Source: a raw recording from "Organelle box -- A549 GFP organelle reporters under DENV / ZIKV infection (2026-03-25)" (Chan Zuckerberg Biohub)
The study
Live human A549 lung adenocarcinoma cells, each well carrying one GFP-tagged organelle marker, were imaged in 3D every 6 h on a spinning-disk confocal in two uninfected wells, a dengue-infected well and a Zika-infected well.

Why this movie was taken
It is one of many fields collected to record organelles and cell form under each condition; it was not chosen for any event. This field is from the dengue well (C1). Left: GFP-tagged NPM1, a nucleolus marker, as a maximum projection that may not span the whole cell depth (gamma 0.7; the brightest parts can saturate). Right: label-free phase, one plane, reconstructed from brightfield. There are 4 frames, at 0, 6, 12 and 18 h after the first frame; filming began a few hours after virus was added, exact delay and dose not given. Scale 0.353 µm per pixel, with the fluorescence reduced in size. No channel reports which cells are infected. Cells can move, divide or detach unseen between frames. Bleaching, drift and focus are uncorrected. Fields of one well may overlap and are not independent replicates. Uninfected and Zika fields share the layout and fixed contrast.

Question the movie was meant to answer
Do the NPM1 signal, the nuclei, or the number and form of the cells change over 18 h in a dengue-exposed well, and if so, how does this compare with uninfected wells?

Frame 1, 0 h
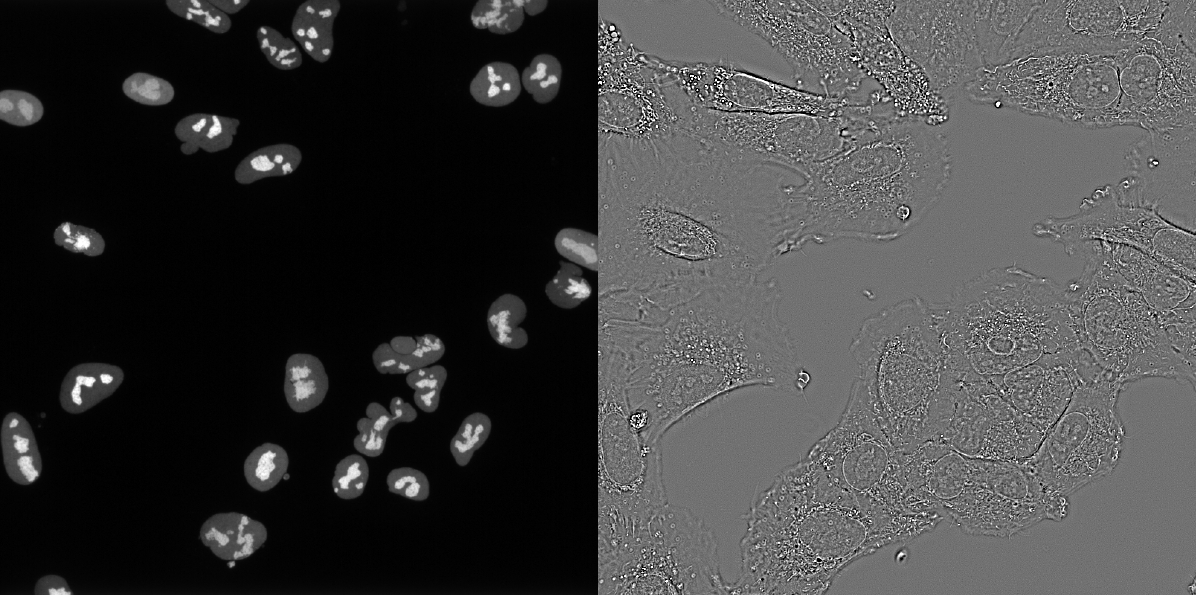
These A549 cells keep NPM1 mainly in the nucleolus, where it forms much of the outer, granular layer. Ribosomal subunits assemble there around rRNA transcribed by RNA polymerase I. NPM1 also exchanges with the nucleoplasm, so its distribution reports on nucleolar state: in other work, blocking rRNA synthesis rounds up nucleoli, and several stresses release NPM1 into the nucleoplasm. Dengue copies its RNA on ER membranes in the cytoplasm, but its capsid and NS5 proteins can enter the nucleus, and capsid can reach nucleoli. The experiment therefore asks whether exposure disturbs nucleoli, nuclei or cell survival.

At this point most nucleoli look active: NPM1 fills large, irregular, often branched bodies above a dimmer, even nucleoplasm, without general dispersal. A few nuclei, near the upper left and right edges, have weaker nucleolar contrast, perhaps from differing reporter level or nucleolar state. All the clearly visible nuclei are in interphase. Several in the crowded cluster are deeply lobed, and small NPM1-positive bodies beside some nuclei may be blebs or micronuclei. This probably reflects the unstable genome of a cancer line, though an early viral effect cannot be excluded. The cells are flat, granular and well attached, with open space between groups. Nothing here identifies infected cells.

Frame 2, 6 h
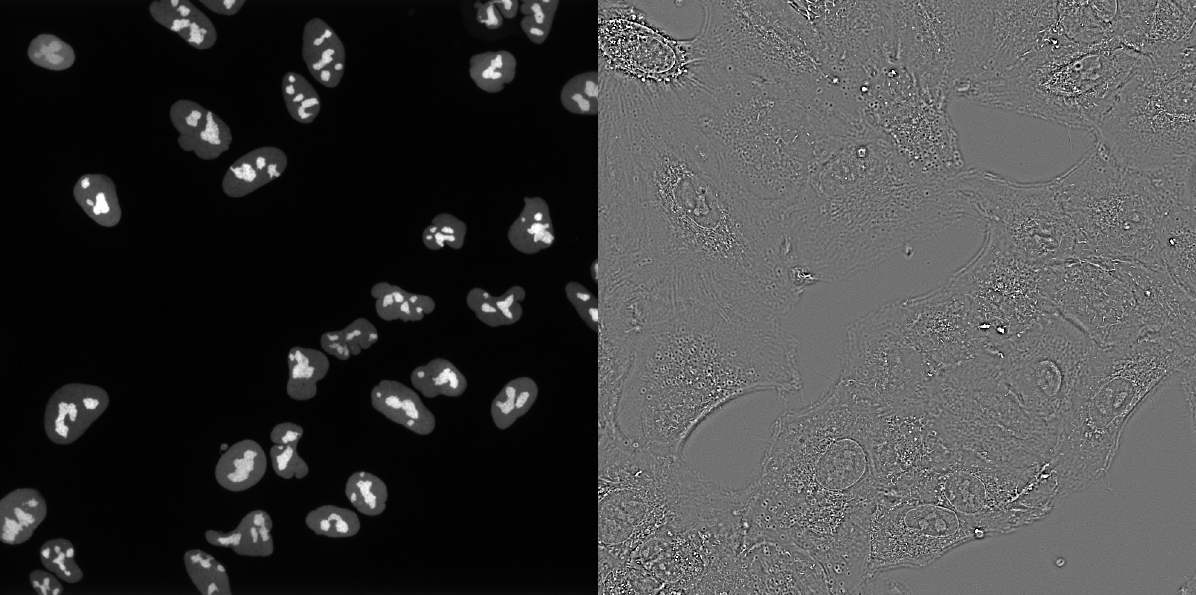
The cells have spread and migrated while keeping their nucleoli working, so this interval shows a growing, motile culture, with no sign of virus-induced collapse. Flat lamellae have roughly halved the cell-free area, and the neighbouring groups have met, leaving smaller gaps with smooth, concave edges that are probably under actomyosin tension. About 33 nuclei are in view, up from roughly 28. Immigration and unseen division could both contribute, and no mitotic figure is visible.

NPM1 still fills large, irregular nucleoli, with neither general dispersal nor the rounding expected if rRNA synthesis were blocked. One exception lies at the upper edge, toward the right: a cell with a lobed nucleus has bright nucleoli but also a faint halo of NPM1 filling its cytoplasm. Its nuclear envelope may be leaking, or it may still be re-importing NPM1 after a division. Deep lobes persist elsewhere. The sparse cells can be followed, but in the crowded cluster many nuclei cannot be matched. Migration and crowding probably deform already soft or irregular nuclei.

One nucleus near the upper left has weak nucleolar contrast and lies in a compact, thick cell fringed by fibres, probably left by retraction. It may be stressed or infected, but such low-contrast nuclei were already present at 0 h.

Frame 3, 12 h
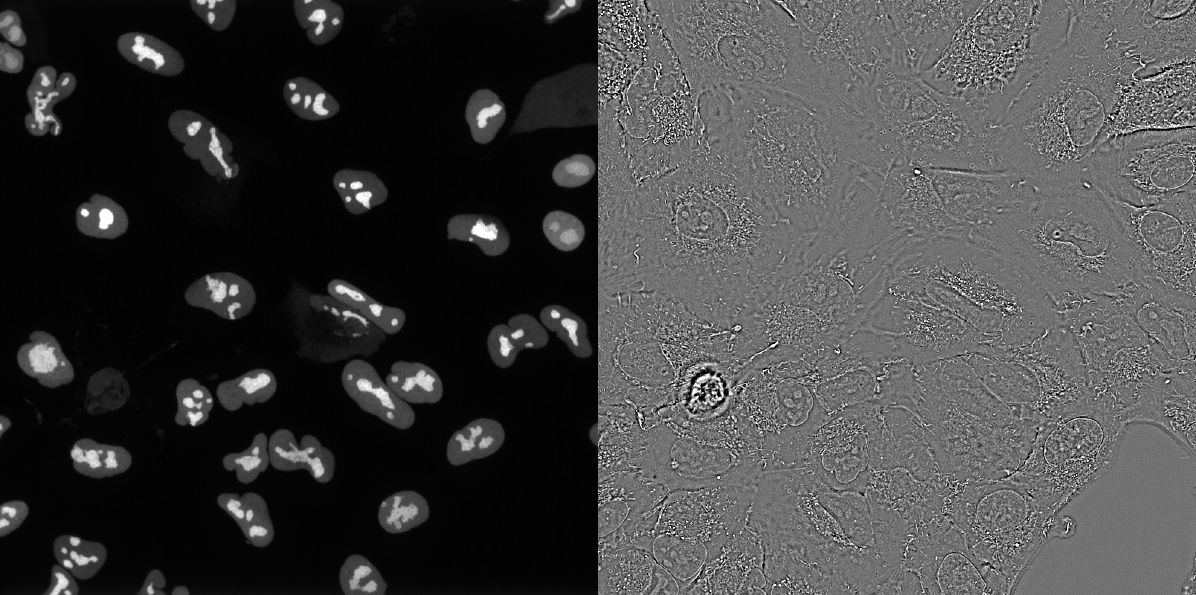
The culture keeps filling in, and most cells keep large, irregular nucleoli, but a few now have NPM1 outside the nucleus. Cells have closed nearly all the gaps except one at the lower right, and nearly 40 nuclei are in view.

One cell near the right edge is very probably dividing. NPM1 is spread evenly through its whole wedge-shaped body, with no nucleus or nucleoli and only a small dark patch that may be chromosomes; it is thick and granular in phase. Cells in the uninfected wells look the same in mitosis, with a darker band where the chromosome plate lies, and they too stay angular instead of rounding fully. So division contributes to the rising count, alongside any immigration.

The central cell differs. Faint NPM1 fills its cytoplasm, yet bright nucleolar strands and fragments remain, beside an intact elongated nucleus. Mitosis should have dissolved them, so its nuclear envelope has probably ruptured and leaked nucleoplasmic NPM1. A lobed nucleus at the upper left that was intact at 6 h now has a much fainter cytoplasmic halo, perhaps a smaller leak. Uninfected wells also contain cells with bright nucleoli and cytoplasmic NPM1, so this pattern does not mark infection.

A cell at lower left has rounded into a refractile, granular body with weak, patchy NPM1 and fine retraction fibres. It is probably dying. Dengue could contribute, but ordinary turnover could too.

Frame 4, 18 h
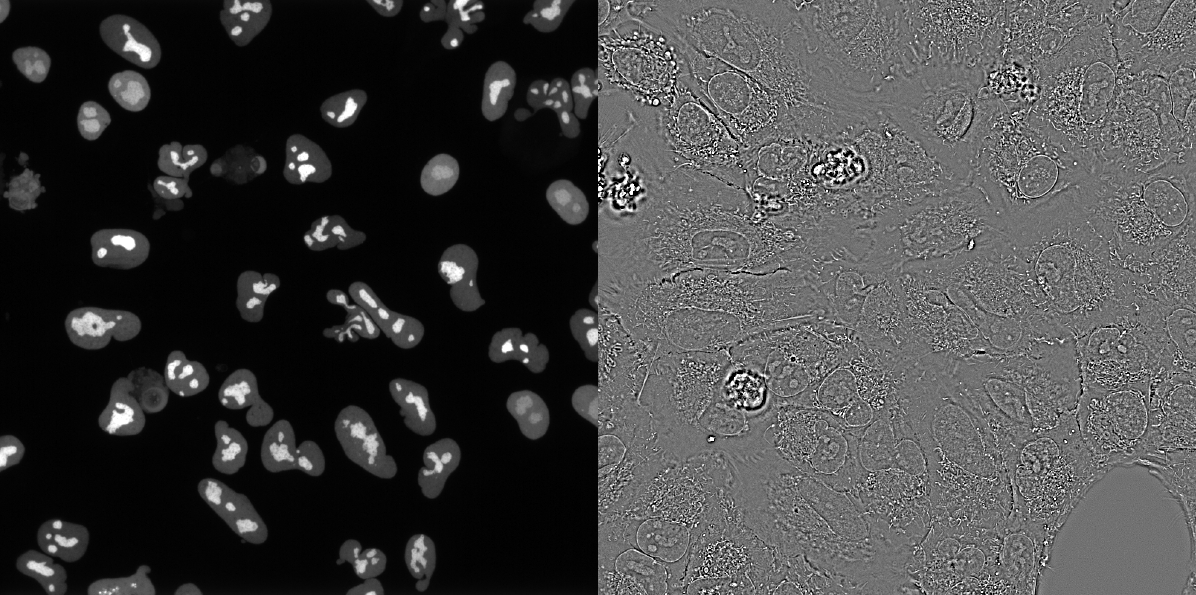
Most cells keep working nucleoli and the layer crowds further, to roughly 45 nuclei, but cell death is now plainer. Four cells or more are refractile, granular bodies, against one at 12 h. Three of them show weak NPM1 with no normal nucleoli: one has a blebbed outline, the others caps or a ring. This fits apoptosis with nuclear breakdown. The lower-left body persists near its 12 h position; if it is the same cell, mitotic rounding is unlikely. Four uninfected fields show no such collapsed cells at this time, so dengue may contribute, but these are few fields and the dead cells cannot be shown to be infected.

The central leaking cell has apparently recovered: its cytoplasmic NPM1 has cleared, and thin nucleoli lie within a deeply lobed nucleus. Envelope resealing and NPM1 re-import would explain this; in other cells, nuclear signal recovered from rupture with half-times of about an hour (PMC4962089). Near the position of the dividing cell at the right edge, a multilobed or micronucleated cell has dim nucleoplasm, bright nucleoli and faint cytoplasmic NPM1. It could be the product of an abnormal mitotic exit, or another cell with a leaking nucleus.

Low-contrast nuclei are somewhat commoner, about 8 of 42 measured against 4 of 32 at 12 h. Their nucleoplasm is brighter and their nucleoli dimmer than in neighbours, so the balance of NPM1 differs, not only its amount. Uninfected fields contain such nuclei too, so none can be called infected.

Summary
NPM1 concentrates in the nucleolus, where ribosomal subunits assemble, and exchanges with the nucleoplasm, so its distribution reports on nucleolar, nuclear-envelope and mitotic state. In most of these dengue-exposed A549 cells, large, irregular NPM1 bodies persist from 0 to 18 h, which suggests continued ribosome production but does not measure it.

The culture meanwhile fills in. Flat lamellae spread and separate groups meet by 6 h; by 12 h most gaps are closed, and one remains at the lower right at 18 h. Nuclei in view rise from about 28 to 33, then nearly 40 and roughly 45, by division, immigration or both. Many nuclei are lobed or budded throughout.

A faint cytoplasmic NPM1 halo surrounds one lobed nucleus at 6 h. At 12 h, one flat cell has evenly dispersed NPM1 and is very probably in mitosis; the central cell keeps nucleolar strands while NPM1 fills its cytoplasm, probably through a ruptured envelope; and one cell is a refractile, rounded body. By 18 h, the central cell has apparently regained nuclear NPM1, and at least four refractile bodies, three with weak, disordered NPM1, indicate cell death. Nuclei with low nucleolar contrast are somewhat commoner.

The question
Partly answered. Most cells keep nucleolar NPM1 and attached, spread bodies, and nuclear number rises, so this field shows neither general nucleolar disruption nor widespread cell loss. A minority changes: NPM1 disperses in isolated cells, and cells die late.

Four fields from the two uninfected wells share most of this. Nuclei there also multiply, by about 1.4 to 1.8 times against 1.7 here; lobed nuclei are common; the contrast between nucleoli and nucleoplasm in ordinary nuclei is similar; and cells with cytoplasmic NPM1 occur. Low-contrast nuclei vary there from none to about a fifth of a field, and the fifth reached here at 18 h is at the top of that range. Two features differ. At 18 h this field has at least four collapsed, refractile cells and another dengue field has two, while the uninfected fields have none, although one had a single body at 12 h. Also, every uninfected field catches newly divided pairs with mottled nuclei and cytoplasmic NPM1, while this field shows none. Both could be effects of dengue, but this field began denser, infected cells are unmarked, and one well with few, possibly overlapping fields cannot settle it.

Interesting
1. Dispersed NPM1 has at least two origins. The 12 h cell near the right edge matches mitotic cells in uninfected wells, where NPM1 fills an angular cell and the chromosome plate looks dark. NPM1 is known to join the chromosome coat in mitosis (PMC4032110), but no bright coat shows in those cells, so the central cell's bright strands are more likely nucleolar remnants after envelope rupture. Confidence is high for dispersal, fairly high for the mitosis, moderate for the rupture. Imaging every 5 min with a histone marker and an NLS reporter would test this.

2. Low-contrast nuclei, often smooth ovals and some close together, have about 1.5 times the usual nucleoplasmic NPM1 and nucleoli about 0.6 times as bright. Lower reporter expression alone would not do that. They might be recent sisters, a distinct cell state, or cells with nucleolar stress; uninfected wells have them too, so infection is not needed. Confidence in the shifted balance is good, in its cause low. Lineage tracking, nascent-rRNA labelling and dengue NS3 or E staining would help.

3. Late deaths are the clearest candidate for an effect of dengue. Crowding is an alternative, since this field is denser than the uninfected ones. Confidence is low to moderate. A caspase reporter with dengue antigen staining, in fields matched for density, would separate them.

